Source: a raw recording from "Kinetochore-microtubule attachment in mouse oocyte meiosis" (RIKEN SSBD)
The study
The authors examine how the stability of kinetochore-microtubule attachments is regulated in space and time during meiosis I in mouse oocytes, including the roles of kinases, a phosphatase and the protein BubR1.

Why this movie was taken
It is one of a set of oocytes expressing wild-type or mutant mEGFP-BubR1. Which form this oocyte had is not recorded; the meaning of "CAD" in the file name is not explained. Left: confocal fluorescence, a maximum projection of 17 planes 1.5 µm apart, so depth is lost; green is mEGFP-BubR1, magenta is H2B-mCherry (chromosomes). Right: transmitted light, middle plane only. There are 63 frames about 15 min apart, 0 to 928.6 min; the stage at time 0 is not recorded, and no treatment time is given. Field 30 µm, 0.068 µm per pixel. Fifteen frames are missing and black. Whole-field jumps are probably microscope re-centring. Images are smoothed, gamma 0.8, with one fixed contrast per channel; a weak channel may show mostly background, and bleaching is uncorrected.

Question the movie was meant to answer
Where, when and how strongly does the BubR1 signal appear relative to the chromosomes, and how do the chromosomes behave over the recording?

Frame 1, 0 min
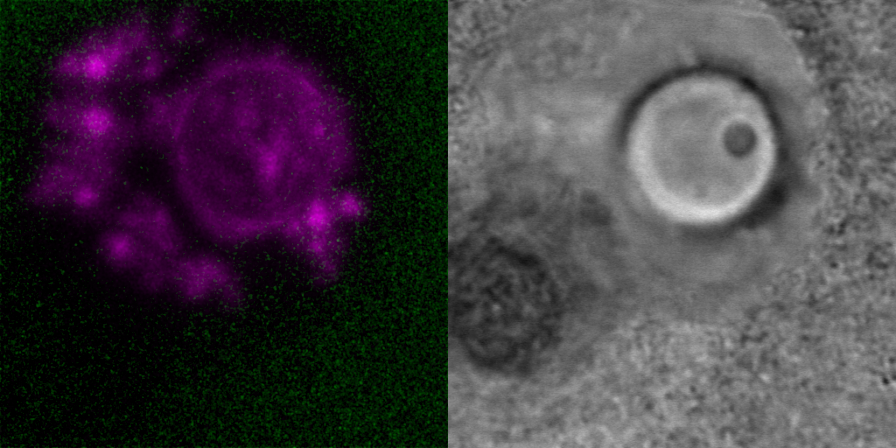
This is a mouse oocyte in meiosis I, whose 20 bivalents (paired homologous chromosomes) must attach to a spindle built without centrosomes. In this system, the nuclear envelope breaks down, the bivalents gather and congress, and stable kinetochore-microtubule attachments form only gradually over hours. Elsewhere, BubR1 loads onto unattached or weakly attached kinetochores, supports the spindle checkpoint and recruits PP2A-B56 phosphatase, which opposes Aurora kinases and so stabilises attachments. In mouse oocytes BubR1 is needed for robust attachments, but reportedly need not sit at kinetochores to provide this (PMC7072534). mEGFP-BubR1, wild-type or mutant, tests where and when that protein acts; H2B-mCherry reports the chromosomes.

The oocyte is at the germinal vesicle stage. Its nucleolus is intact, a smooth sphere about 10 µm across with an internal vacuole, lying in a clear nucleoplasm bordered by granular cytoplasm. Chromatin still coats the nucleolus as a rim, while other chromosomes lie as separate clumps around the nuclear periphery; their brightest spots are probably pericentromeric heterochromatin.

No kinetochore BubR1 is detectable. The weak diffuse mEGFP-BubR1 lies over the cytoplasm and is nearly absent around the chromosomes. The nucleus therefore still excludes the protein, which indicates an intact envelope.

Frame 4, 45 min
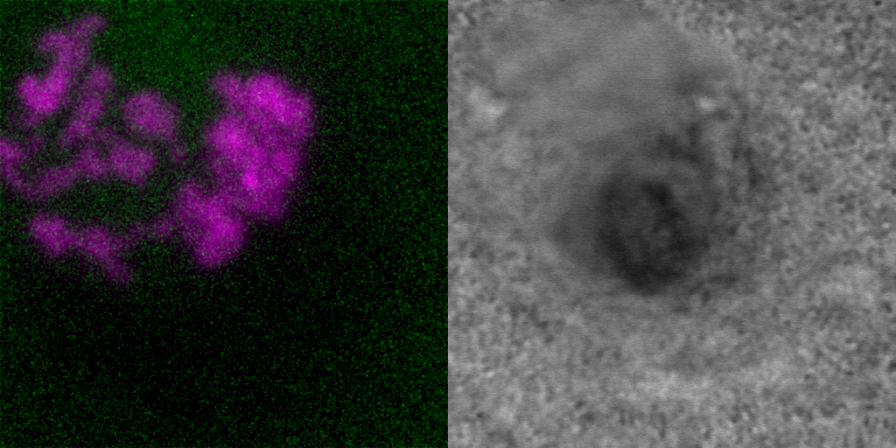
The oocyte has left prophase arrest: the nucleolus disassembles and the nuclear envelope breaks down, with most of the change falling between 30 and 45 min. In other oocytes, Cdk1-cyclin B drives these steps. Chromatin was already coarsening at 30 min, while the nucleolus was still sharp and mEGFP-BubR1 was still kept out of the nucleus. By 45 min the nucleolus is gone, its chromatin coat has collapsed into a compact cluster, and the other chromosomes form thick, brighter rods, as expected if condensin packs the bivalents. A focus shift alone would not explain this chromatin remodelling.

mEGFP-BubR1 is now diffuse around the chromosomes, at least as strong there as in the outer cytoplasm. A cytoplasmic pool that was excluded at 30 min has therefore entered, which is the most direct sign here that the envelope has lost its barrier. No kinetochore foci stand out yet. The dark granular body now lies closer to the chromosomes; it may be an organelle or microtubule-organising cluster moving inward.

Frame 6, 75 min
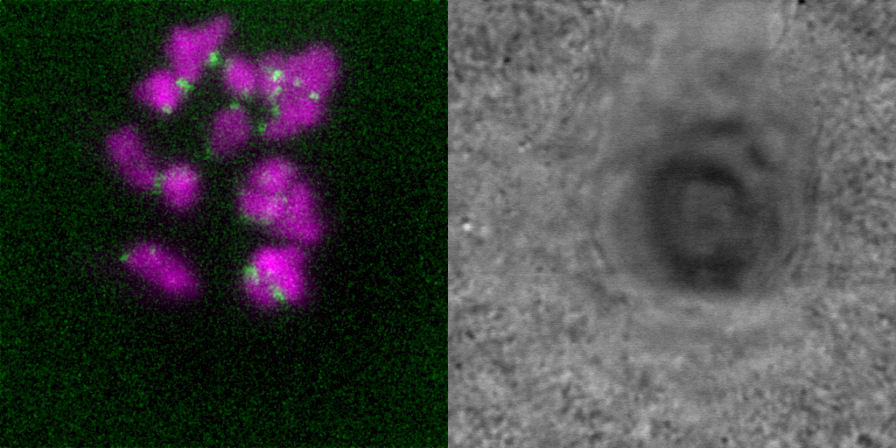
Kinetochores are now loading mEGFP-BubR1 as the oocyte enters prometaphase I. The first faint foci appear at 60 min, about 15 to 30 min after probable nuclear envelope breakdown, and by 75 min they are brighter and more numerous. They sit at chromosome ends or edges, as expected because mouse centromeres lie near chromosome ends. This form therefore still reaches kinetochores, where BubR1 typically marks absent or immature attachments, but its ability to recruit phosphatase remains untested. Fewer foci stand out than the 40 homologue kinetochores expected, probably because some overlap or remain too dim.

Meanwhile, the bivalents shorten and thicken, and the crowded chromatin resolves into compact bodies, consistent with continuing condensation. They surround chromatin-poor gaps and are not aligned. Many foci face these gaps, although others do not, and projection hides depth.

The dark granular body widens into a ring about 9 µm across that overlaps the chromosome group. It might include organelles around a nascent microtubule mass, but tubulin is unlabelled.

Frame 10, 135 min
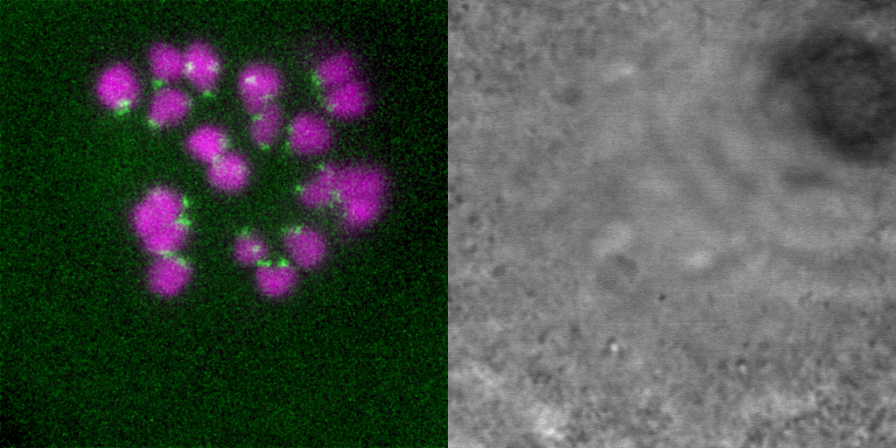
The bivalents are spreading apart and compacting in early prometaphase I, while their kinetochores keep mEGFP-BubR1. By 135 min most bivalents are short, rounded bodies around a chromatin-poor centre. Many foci now point inward, though some lie over chromatin or face outward. In other mouse oocytes, bivalents spread over the surface of a growing microtubule ball before a bipolar spindle forms. A similar mass probably fills this centre, with kinetochores contacting its microtubules, but no plate or clear spindle axis is visible.

A few oval bivalents carry foci at both ends, best seen at 105 min, as expected for homologous kinetochores on opposite sides. Persistent BubR1 suggests that attachments remain immature. The diffuse BubR1 signal also rises slightly, perhaps through continued translation of the construct.

The dark granular body moves away from the chromosomes to the edge of the group between 90 and 135 min, making my suggestion that it surrounds the nascent microtubule mass less likely; it may be an organelle cluster.

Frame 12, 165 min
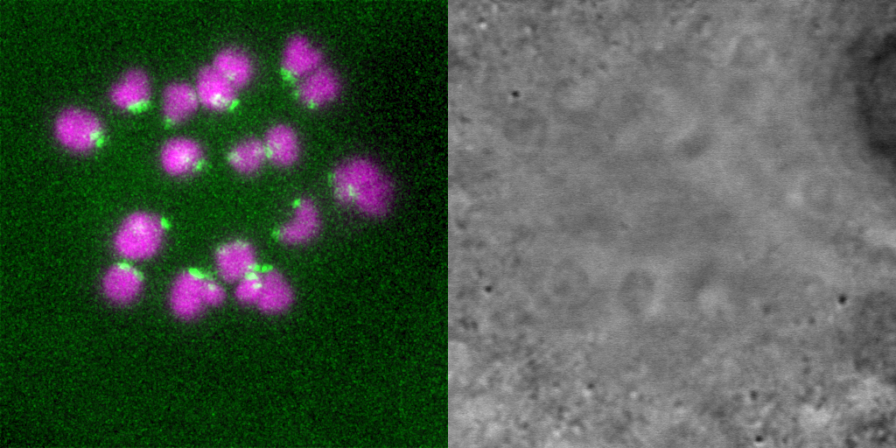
The kinetochores accumulate more mEGFP-BubR1 while the bivalents stay spread in early prometaphase I. Many foci are brighter and larger by 165 min, and several have become short bars on the chromatin edge. The surrounding diffuse signal rises too, so growing supply of the construct probably contributes, but BubR1 is clearly being retained at kinetochores. The bars could be neighbouring sister kinetochores, an enlarged outer kinetochore or stretching by microtubules; projection cannot separate these.

The chromosome group widens modestly, from about 20 to 23 µm, and its central gap opens further. Most peripheral bivalents turn their foci toward this gap. One curved bivalent carries foci at both tips, bent inward, as expected if both homologous kinetochores contact a central microtubule mass. This strengthens the microtubule-ball interpretation, although tubulin is unseen. Individual bivalents also change position between frames, and no plate forms, so stable bipolar attachment probably remains incomplete.

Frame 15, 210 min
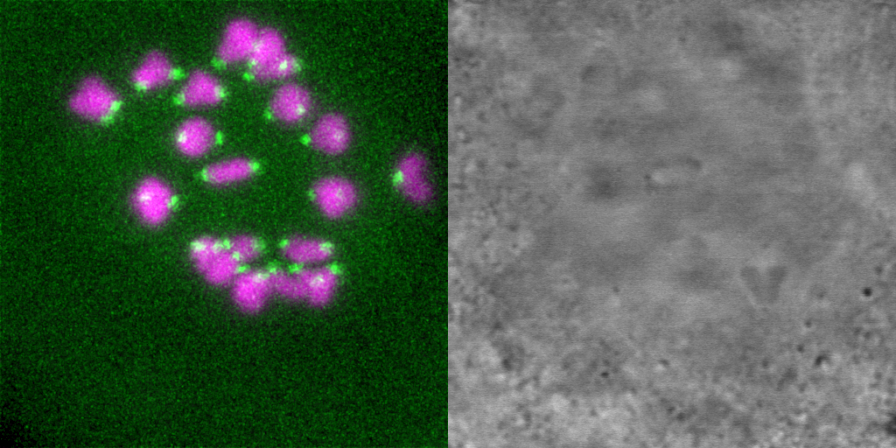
Some bivalents are beginning to come under opposing pull, as expected when homologous kinetochores attach toward opposite spindle poles. By 210 min a central bivalent is a straight rod with mEGFP-BubR1 at both tips, about 3.7 µm apart, and another in the crowded lower group looks similar. At 165 and 195 min most bivalents were rounded or bent, with foci on the side facing the centre. Both rods, and a few less stretched bivalents, lie along roughly the same direction, so the microtubule mass is probably becoming bipolar. The central rod is also visible in the transmitted-light middle plane, suggesting that it lies within the mass.

Attachment is uneven: many bivalents still form a ring with foci turned inward, one lies well outside it, and no plate has formed. Even the stretched bivalents retain bright BubR1, so tension has not visibly stripped it away. The earlier bars now appear mostly as compact foci protruding beyond the chromatin, consistent with pulling on kinetochores, although rotation could contribute.

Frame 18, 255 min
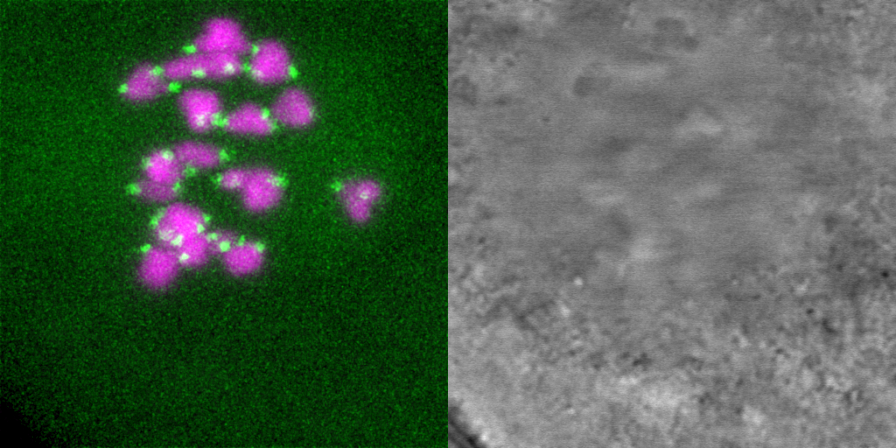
The bivalents are congressing: most have gathered from a ring into a broad, uneven belt, consistent with the spindle becoming bipolar. Along the common stretch direction, the main group narrows from about 19 to 13 µm, while staying about 18 µm long across it. Most of this happens between 225 and 255 min, and bivalents now occupy the former central gap. At 225 min the ring was still open, but more central bivalents already carried mEGFP-BubR1 at opposite ends along that direction, so biorientation probably began before the collapse. Microtubule motors and chromosome-arm forces may help move the bivalents.

Attachment remains uneven. Bivalents are staggered and some tilted, and one lies several micrometres outside the belt with a focus facing it, probably near a spindle pole. Paired foci are no farther apart than on the earlier central rod, so tension has not visibly increased. Most kinetochores keep distinct BubR1, although a few foci are faint or hidden by projection; its retention cannot by itself separate immature attachment from tension-independent binding.

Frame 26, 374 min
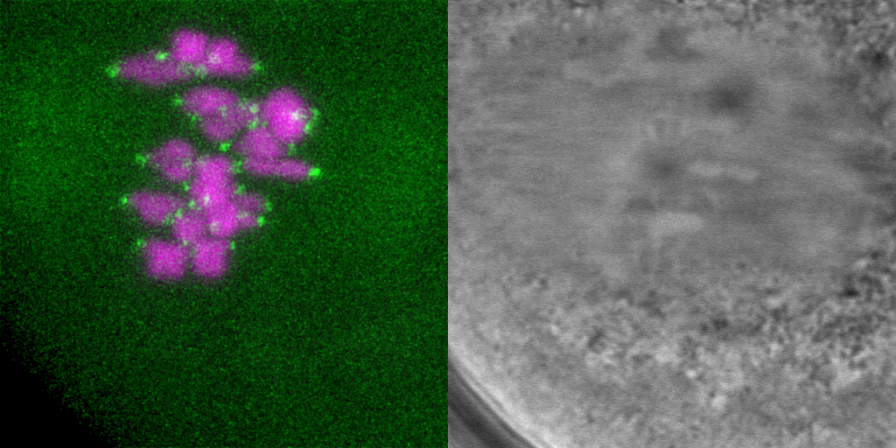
The bivalents come under stronger opposing pull on a bipolar spindle, and the outlying one is brought in: it nears the belt at 270 min, and by 315 min none lies isolated. Most bivalents now point along one axis with mEGFP-BubR1 at their tips, and several become slender rods with tips about 4.5 to 5 µm apart, against 3.7 µm earlier, although overlap makes some pairings uncertain. Fibrous, granule-poor cytoplasm along the same axis in transmitted light fits a spindle.

Kinetochore BubR1 declines gradually while about 40 foci stay visible. Their summed signal falls to about three quarters of its 255 min level by 285 to 315 min, and to about half by 359 to 374 min, consistent with attachments maturing. Diffuse BubR1 on the two poleward sides holds steady and stays about 1.4 times denser than cytoplasm beside the belt, so bleaching alone is unlikely. This axial haze was already present at 255 to 270 min, so it is not an obvious product of the later kinetochore loss. BubR1 may associate with the spindle, although an organelle-poor spindle region could also hold more of a soluble protein.

Alignment improves little. From 315 min the bivalents shift but remain staggered across about 13 to 14 µm, without a tight plate. Bright foci persist on some displaced bivalents' outward tips, so maturation is probably uneven.

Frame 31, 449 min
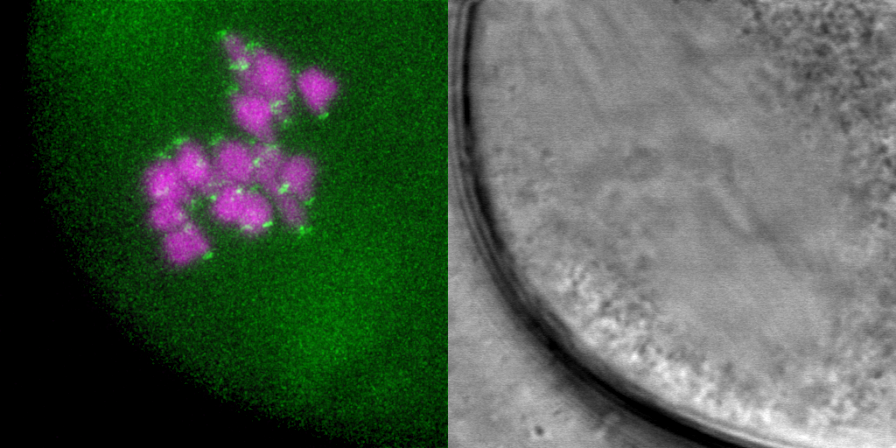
The spindle has turned and its chromosomes lie nearer the oocyte cortex, possibly the start of its off-centre move. The axis, marked by the diffuse mEGFP-BubR1 and paired kinetochores, swings by roughly 50°, mostly after 419 min, and the gap between chromosomes and cell edge shrinks from about 11 to 8 µm. Actin drives such relocation in other mouse oocytes, but the whole oocyte may have rolled, and only one plane shows the edge.

The diffuse BubR1 clouds keep to the two poleward sides as the axis turns and become somewhat denser, which supports an association with the spindle, most clearly toward its ends.

Alignment improves and then slips. The belt is tightest at 404 to 419 min, about 12 µm along the axis, although one stretched bivalent protrudes toward a pole from 404 to 434 min with a bright outward focus. By 449 min bivalents reach toward both poles and a gap divides the group, which again spans about 13 µm. They look rounder, perhaps from tilt rather than lost tension. Kinetochore BubR1 stops falling and levels off at roughly a third of its peak, with about 35 to 40 foci and some short bars. Homologues have not separated; anaphase I has not begun.

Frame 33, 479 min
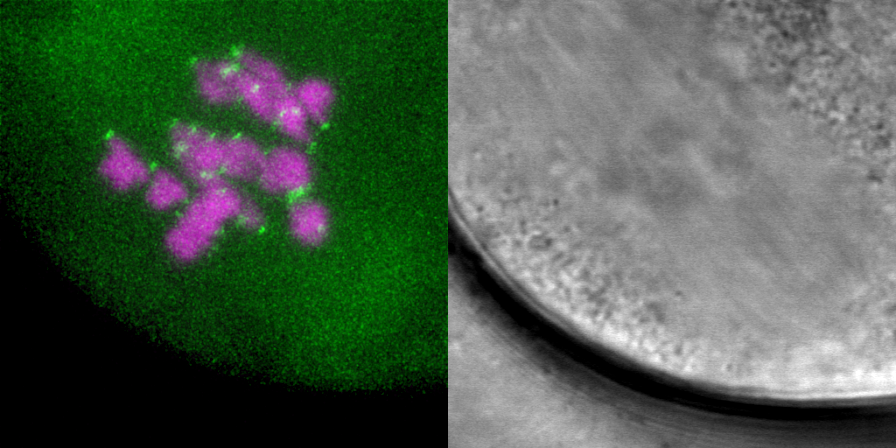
The oocyte stays in meiosis I with its bivalents still shuffling on the spindle instead of settling into a plate. The gap dividing the group at 449 min is remodelled by 464 min, and by 479 min the bivalents form loose rows. The main gap between these rows runs roughly along the spindle axis, so this is not homologues separating. The group still spans about 14 µm along that axis, and small bodies lie displaced toward both poles. Such reshuffling probably reflects attachments being made, lost or unevenly pulled, though spindle rotation in projection also contributes.

Kinetochores keep mEGFP-BubR1, mostly as small foci. A brighter bar lies between two bivalents on one poleward side, perhaps where attachment is less mature or where foci overlap.

The cytoplasmic fibres and the two diffuse BubR1 clouds change orientation together, which again supports spindle-end association. The chromosomes stay about 8 µm from the cell edge, so the possible move toward the cortex has not visibly continued.

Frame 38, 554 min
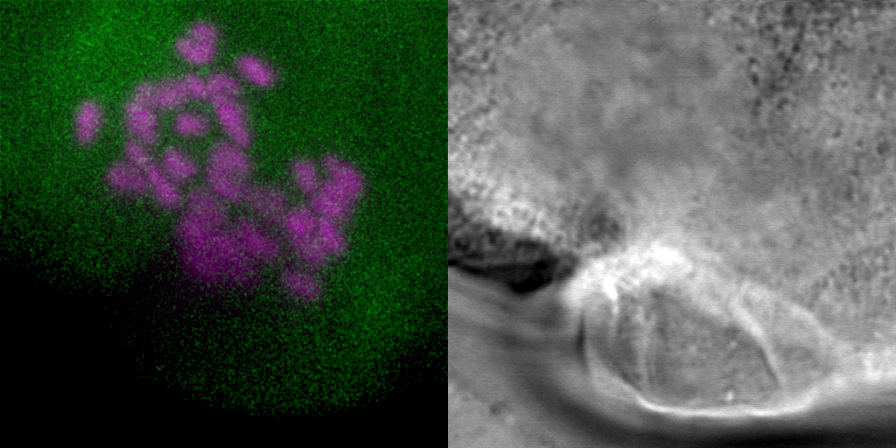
The oocyte has entered anaphase I and is extruding a polar body. Between 539 and 554 min the bivalents give way to smaller, more numerous bodies in two broad sets, probably separated homologues. One set stays in the oocyte as a loose ring with outliers; the other, partly blurred, lies at or near a granular compartment about 14 µm wide, bordered by an indented cortex. In other mouse oocytes, Cdk1 inactivation triggers anaphase and at the same time an actin-driven push that makes the cortex protrude (PMC6168559), so both changes falling within one interval is not surprising.

Kinetochores still carry mEGFP-BubR1 at 539 min, with about 35 foci whose summed signal is close to the 404 min level. No foci remain at 554 min, fitting loss at anaphase rather than further gradual decline; dimmer chromosomes suggest that focus contributes. Until then the bivalents were staggered, so anaphase began without a tight plate. The first meiotic division is known to tolerate a few misaligned bivalents (PMC3898714).

Segregation looks disorderly: both sets are scattered, with chromatin between them, perhaps lagging. Whether numbers are unequal cannot be counted in projection, and cytokinesis completion is unclear.

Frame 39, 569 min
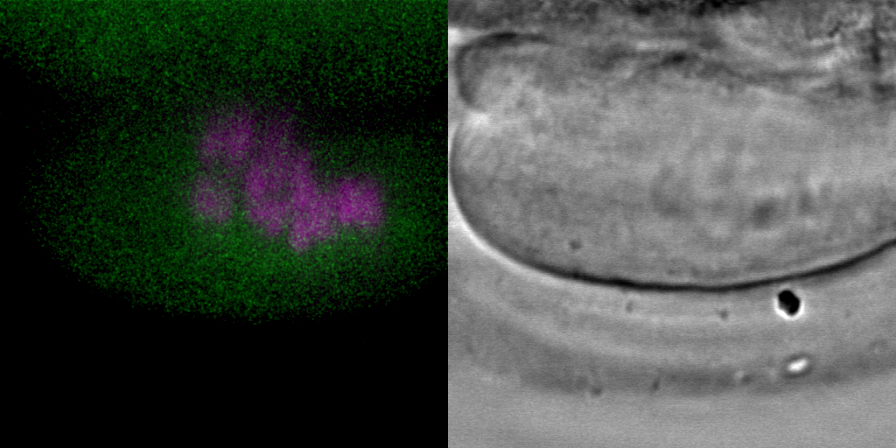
The oocyte has pinched off much of a large, flattened polar body that contains one set of chromosomes. A smooth-edged lobe, more than 28 µm long and about 14 µm deep, now bulges under the zona pellucida, and a dark cleft separates much of its mEGFP-BubR1 haze from the oocyte's. The cleft fades near the chromosomes, so a cytoplasmic neck may remain. Actomyosin constriction probably drove this. The lobe looks much larger than the 14 µm compartment at 554 min, but the field has moved and the section has probably changed, so its growth cannot be measured.

The lobe's chromosomes form a lumpy, irregular cluster about 13 µm long rather than a tight anaphase mass, consistent with disorderly segregation. The oocyte's own set is out of view, probably because re-centring followed the polar body, so its alignment cannot be judged here.

No kinetochore BubR1 is detectable, as expected after anaphase, although the chromosomes are blurred. The diffuse pool is shared between both compartments and appears dimmer in the lobe, perhaps because it is thinner.

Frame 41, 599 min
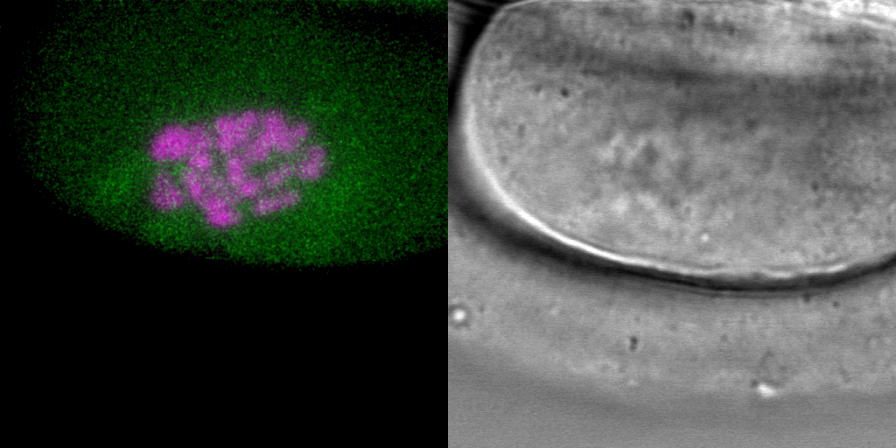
The lobe keeps its chromosomes condensed, as expected because meiosis I leads into meiosis II without an interphase. At 569 min the set was a blurred, lumpy mass; by 599 min it resolves into many short rods and rounded bodies, probably dyads (paired sister chromatids), with gaps between them. Much of this is better focus, so individualisation at this moment cannot be claimed. The set still spans about 12 µm by 8 µm, without obvious order.

No mEGFP-BubR1 foci appear on these sharper chromosomes, which makes genuine release from kinetochores more likely than the focus loss I had allowed for; reloading for meiosis II is not visible here. Diffuse BubR1 fills the gaps and shows no clear nucleus-like zone, so there is no sign of a re-formed envelope. This haze is now about 1.5 times denser right beside the chromosomes than farther out in the lobe, a contrast not seen at 569 min. It resembles the haze over the meiosis I spindle and may mark residual or new microtubules, although better focus and a thicker lobe centre could contribute.

The lobe remains smooth-edged and large, but the oocyte's own set and any connecting neck are out of view.

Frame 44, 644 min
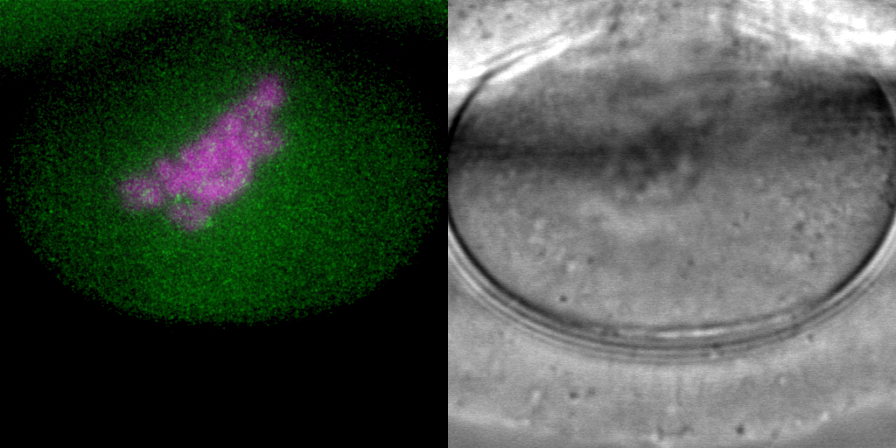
The set of chromosomes in the polar body is gathering into, or turning to show, a narrow band, which could be a rough plate on a small spindle. The dyads covered about 12 by 8 µm with open gaps at 599 min. Those gaps progressively close, and by 644 min most dyads lie in a band about 13 µm long and 5 µm wide, with small groups protruding at one end and one side. Diffuse mEGFP-BubR1 stays concentrated around the set: most strongly at 629 min, and still present but weaker at 644 min. If this haze marks microtubules, as over the meiosis I spindle, the polar body still has meiotic activity. However, a flat, disordered set turning edge-on would also look like a plate, and tubulin is unlabelled.

mEGFP-BubR1 probably begins to return to kinetochores for meiosis II here. Faint specks on the chromosomes outnumber those expected from the grainy haze from 629 min, and about 15 stand out by 644 min, although none is bright.

The compartment is now seen as a broad oval about 28 µm across. Clefts separate it from the oocyte on both flanks, but haze continues faintly between them, so a residual neck remains possible.

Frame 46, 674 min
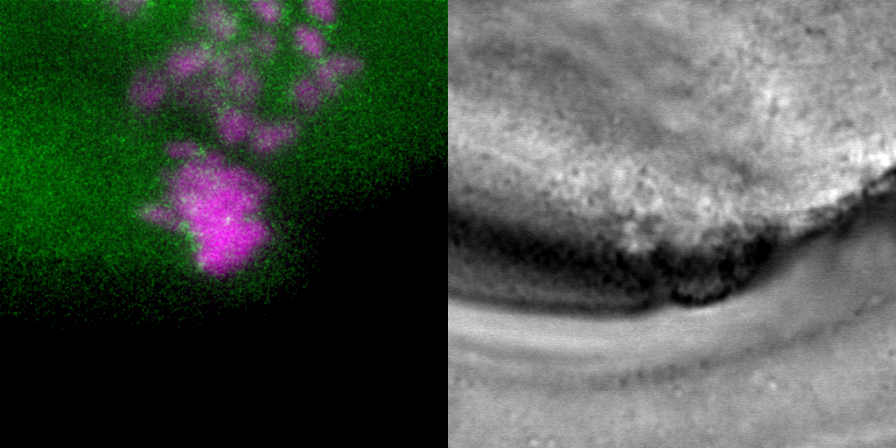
Kinetochores in both chromosome sets now carry mEGFP-BubR1, so reloading for meiosis II is under way. Clear foci line one side of a dense clump beside the cell edge, and others lie on a scattered set deeper in granular cytoplasm; together they are brighter than the first specks at 644 min, although far weaker than in meiosis I. In other mouse oocytes BubR1's partner Bub3 likewise leaves kinetochores at anaphase I and returns in meiosis II (PMC2765619). Such loading fits kinetochores whose attachments are absent or immature.

The two sets are in very different states. The clump, about 8 by 7 µm, is probably the polar body's set, which formed a 13 by 5 µm band at 644 min. Clumping of these dyads or an end-on view could explain the change, so the possible plate is not confirmed. The field has jumped and a time point is missing, so the sets' identities are uncertain. The scattered set, probably the oocyte's own, comprises separate condensed bodies across at least 15 µm. No ordered metaphase II plate is visible, which fits disorderly segregation.

The rounded lobe is no longer recognisable; a changed section is the simplest explanation, although the polar body may have changed shape.

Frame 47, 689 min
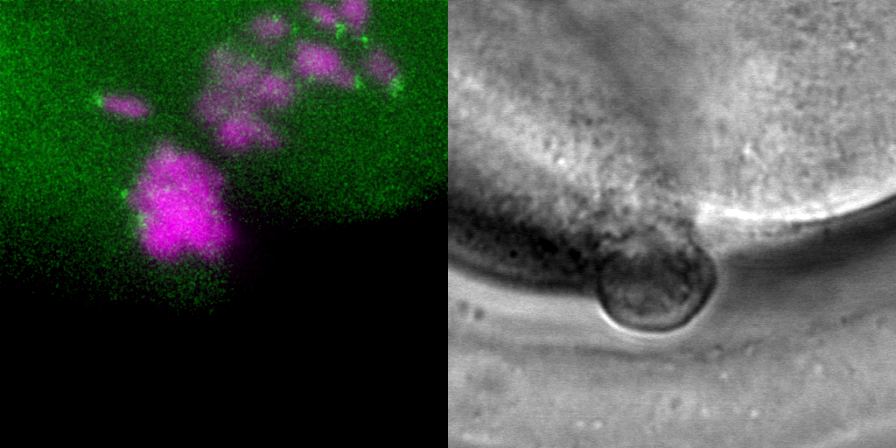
Kinetochores keep their meiosis II load of mEGFP-BubR1, at about the strength reached by 674 min. One isolated rod, about 3.3 µm long, carries a distinct focus at one tip, as expected for a dyad whose sister kinetochores lie together near one chromosome end. Several foci also mark edges of the scattered set, and a few sit on one side of the dense clump. In other systems, such loading signals absent or immature attachments, and the lack of a plate fits this. Other chromosomes show no focus, so loading is uneven or partly hidden.

The clump stays dense and unaligned, about 8 by 7 µm. Beside it, a small bump on the cell edge has become a round protrusion about 8 µm wide. It overlaps only the clump's outer margin and contains little BubR1 haze, so it resembles a cortical bleb more than completed polar body extrusion. Chromatin-driven actomyosin contraction or polar body degeneration could cause it; a changed section may exaggerate its growth. Which compartment holds the clump remains uncertain.

